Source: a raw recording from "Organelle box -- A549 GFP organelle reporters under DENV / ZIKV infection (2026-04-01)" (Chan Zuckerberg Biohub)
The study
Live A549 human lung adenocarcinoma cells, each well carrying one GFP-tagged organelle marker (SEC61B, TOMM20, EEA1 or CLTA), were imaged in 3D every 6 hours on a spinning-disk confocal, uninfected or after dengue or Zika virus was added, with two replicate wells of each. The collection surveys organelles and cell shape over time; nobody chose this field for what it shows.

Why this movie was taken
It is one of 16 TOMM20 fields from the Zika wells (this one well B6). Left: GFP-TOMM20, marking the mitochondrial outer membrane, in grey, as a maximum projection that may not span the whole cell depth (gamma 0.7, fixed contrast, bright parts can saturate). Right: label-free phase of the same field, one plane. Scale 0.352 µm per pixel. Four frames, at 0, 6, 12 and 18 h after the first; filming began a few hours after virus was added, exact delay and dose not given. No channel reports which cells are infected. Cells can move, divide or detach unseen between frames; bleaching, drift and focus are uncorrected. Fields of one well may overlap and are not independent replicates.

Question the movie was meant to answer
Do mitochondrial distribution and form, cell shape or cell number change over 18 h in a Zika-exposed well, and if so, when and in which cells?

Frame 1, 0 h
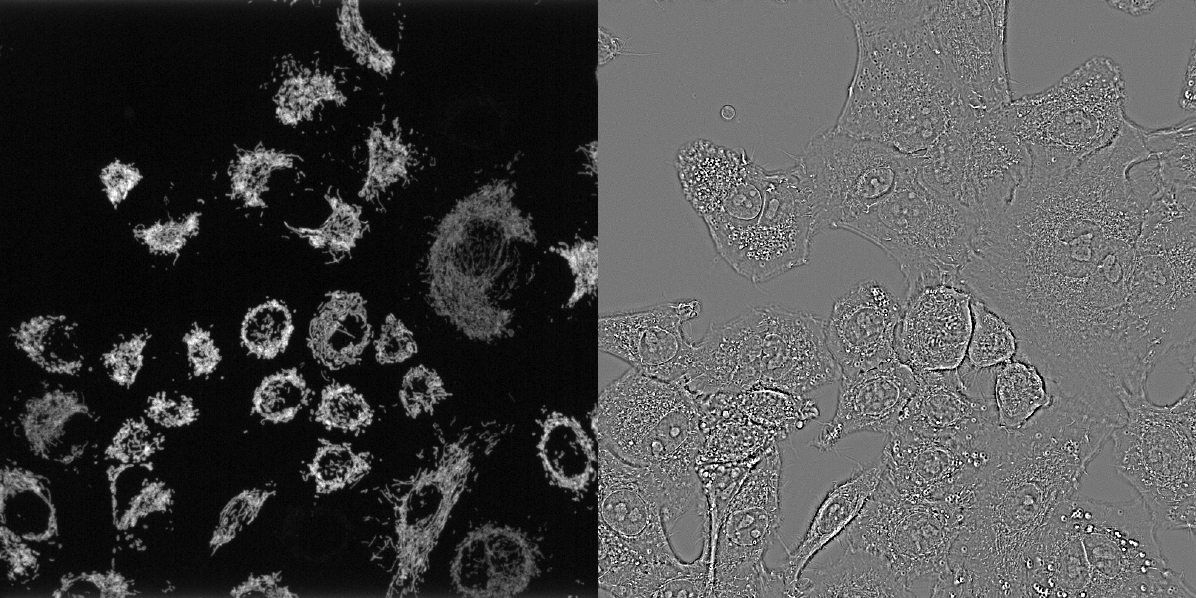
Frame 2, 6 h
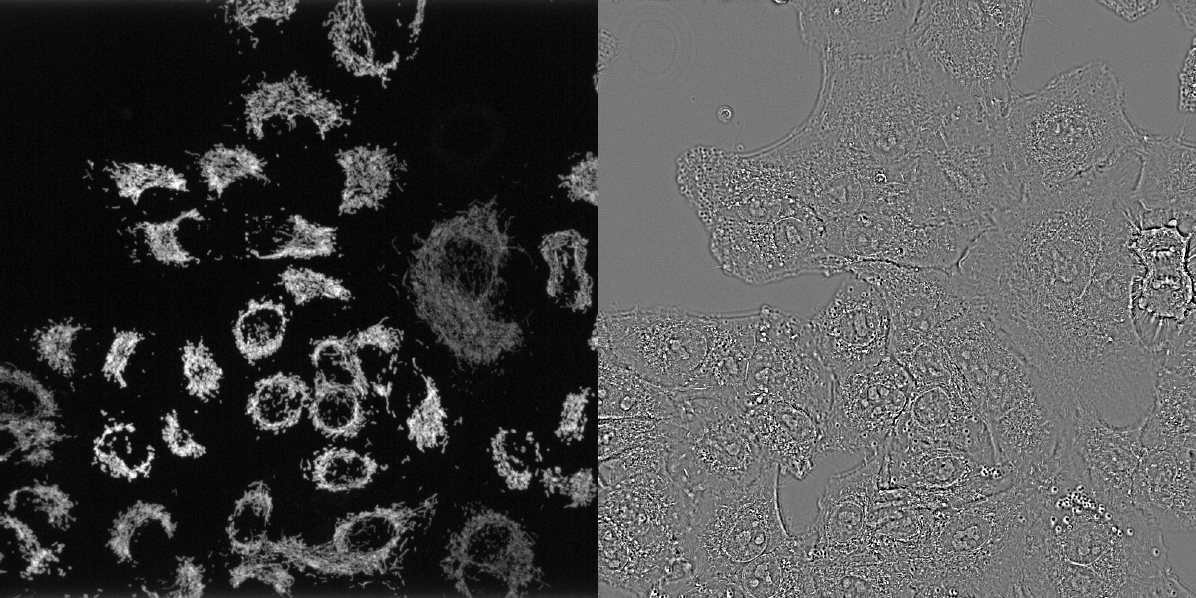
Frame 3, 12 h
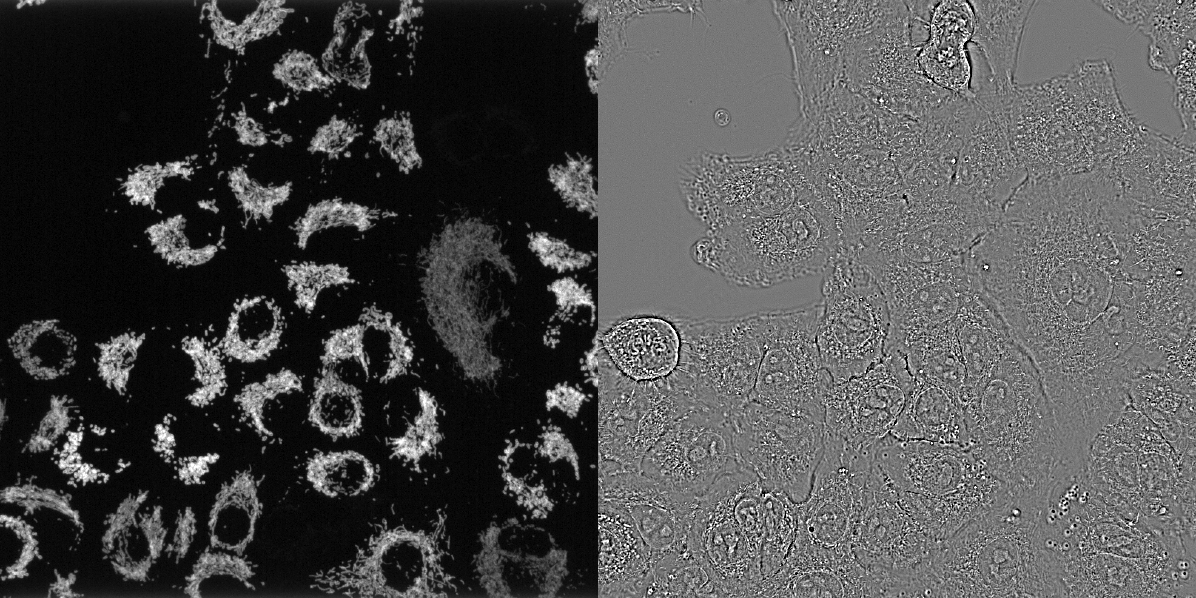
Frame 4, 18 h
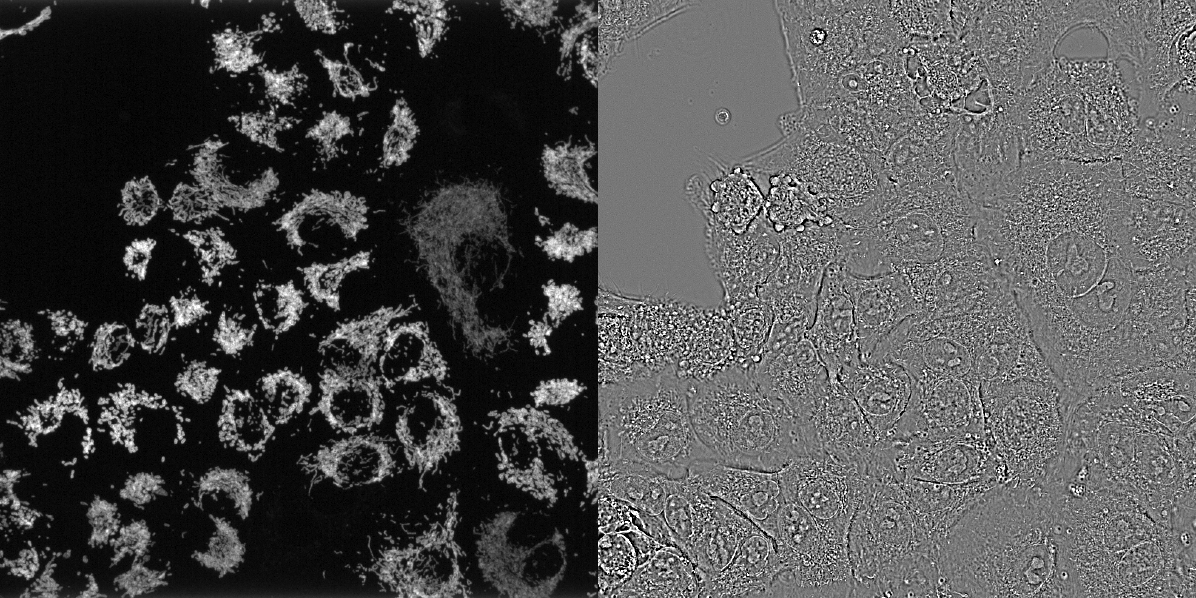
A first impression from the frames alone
Mitochondrial clumping that appears to reverse without cell death. Frames: these two cells hold short, chunky mitochondria at 6 h, clump them into broken, lumpy arcs at 12 h, and have bead-like but dispersed mitochondria at 18 h, still in flat, attached cytoplasm. Fragmentation and clustering therefore seem to separate: clustering eases while the pieces stay short. Inference: motor or tethering changes may have recovered before fusion did. Passing stress, light damage or Zika that does not kill within this window would all fit. Identity across the 6 h gaps is probable only, and uninfected cells of the study also show short mitochondria, though less clumped.

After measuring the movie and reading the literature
Mitochondria pack and loosen; recovery remains unproven
In two neighbouring lung cells of a Zika-exposed well, short mitochondria are more loosely packed at 18 hours than at 12 hours, but their packing at 12 hours was common among the cells measured, only one of the two rose to a peak first, and the film cannot say why.

Three tests that the claim needs cannot be run here: frames dense enough to prove identity, z-stacks to separate clumps from overlap, and readouts of infection, motors or fusion. The statement that motors or tethers recovered before fusion is therefore untested.

What is seen is two cells, compact and granular at 0 h, then flat and attached, with short chunky mitochondria throughout. Both pack their mitochondria more loosely at 18 h than at 12 h. I scored packing as the share of the mitochondrial mask that survives removal of thin parts. A rise to 12 h followed by a fall is present in one of two cells: the west cell in 8 of 9 settings, for example 0.32, 0.52, 0.32; the east cell in 2 of 9, being mostly as compact at 6 h.

Is that unusual? At 12 h, 58-82 of 112 cells in six fields are at least as clumped as the west cell, and 36-79 of 112 as the east, depending on threshold; in the uninfected field, 14-22 and 10-19 of 28. So the 12 h state is common. The change is less so. A rise and fall as large as the west cell's occurs in 0 of 41, 11 of 41 and 6 of 40 tracks at three thresholds, and falls as large as the east cell's in only 1-15% of links. At 18 h both are among the loosest cells. These counts leave room for a real event in this pair.

Mitochondrial area rises 35% and 48% between 12 and 18 h, growth seen in few links (4-5 of 43-44 reach 1.35x). It could move pieces apart, but cell outlines were not measured and both cells were already flat, so spreading as the cause is inference only.

The projection could have produced part of this. A 0.7-px blur turns 18 h readings into 12 h ones, about 4% of the 12 h mask saturates, and the east cell is slightly less sharp then; field sharpness is otherwise steady. Both cells moved 15-22 um in the last gap.

Chunky arcs are visible in 5 of 5 other movies, uninfected included. Rise and fall could not be tested in uninfected cells because that field's 6 h GFP is dim, so I make no claim about Zika in either direction.

The record reports nothing on this. The nearest paper opened shows stable mitofusin-tethered clusters with fusion blocked; others show virus-linked fragmentation, fusion loss or late condensation. I found no report of spontaneous declumping with pieces still short, but the search was brief and one cell does not establish it. Ordinary variation in packing is my best reading, at about 60%.

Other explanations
1. Imaging: slight defocus, depth overlap in the projection or saturation thickens the 12 h clumps; about 20%. For: 0.7-px blur reproduces the shift; 4% saturation; E less sharp at 12 h (0.142 to 0.161); sharpness of cells near the pair rises slightly, 0.135 to 0.144 (6 and 10 cells, partly different). Against: W sharpness similar (0.156, 0.166); field median flat at 0.134, 0.134, 0.136. Z-stacks needed; not available.
2. A real transient clustering, from stress, light or Zika, easing while the pieces stay short; about 12%. For: W's rise and fall in 8 of 9 settings, and loosening in both. Against: E lacks the rise, 12 h packing is common, and W's branches may lengthen. No readout of infection, motors, potential or death.
3. An 18 h cell is a different cell; about 8%. For: 15-22 um moves unseen, similar neighbours. Against: pair order and bright GFP kept. Denser frames needed; not available.

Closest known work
Nearest: PMC9568670 (opened, passages): a mitofusin variant gives stable perinuclear clusters with fusion blocked; its discussion cites work in which up to 30% of mitochondria are in contact and most then separate. Same: clustering and fusion can come apart, and contacts are transient. Differs: engineered mouse cells, no virus, clusters do not disperse by themselves.
PMC13288479 (opened, passages): in A549, mitochondria broadly spread at 16 h and condensed at 30 h of West Nile infection; fixed cells, no reversal; Zika tested for vesicles.
PMC8835529 (opened, passages): plasma-treated tumour cells fragment, then cluster, linked to death; no reversal of clusters.
PMC7785723 (opened, passages): Zika fragments mitochondria at 24 h in neural cells, not A549.
PMC10539660 (opened, passages): Zika shortens mitochondria from 4 h in JEG-3 cells.
PMC4696832 (opened, passages): dengue impairs fusion in A549; MFN1 overexpression clumps mitochondria.
Left as new: at most an untested, one-cell example of clumping that rises and falls in an attached cell.

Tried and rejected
Phase-panel correlation failed (jumps over 200 px) and was not used. An overlay script failed on an unsupported argument. Automatic segmentation fused the pair with neighbours in some frames, so the pair was outlined by hand; a check then applied the population's blob smoothing and kept the largest piece, which can drop detached fragments. My first reading, that the west cell changed little and that flattening from 0 h explains the loosening, did not survive: W peaks at 12 h in 8 of 9 settings and both cells were flat before 12 h. Neighbour density and branch length showed little of the visible clumping. The 0.45/5-px setting reads zero for W and is uninformative. The dim uninfected 6 h frame was excluded from links. The automatic links are not hand-checked and favour slow, isolated cells.

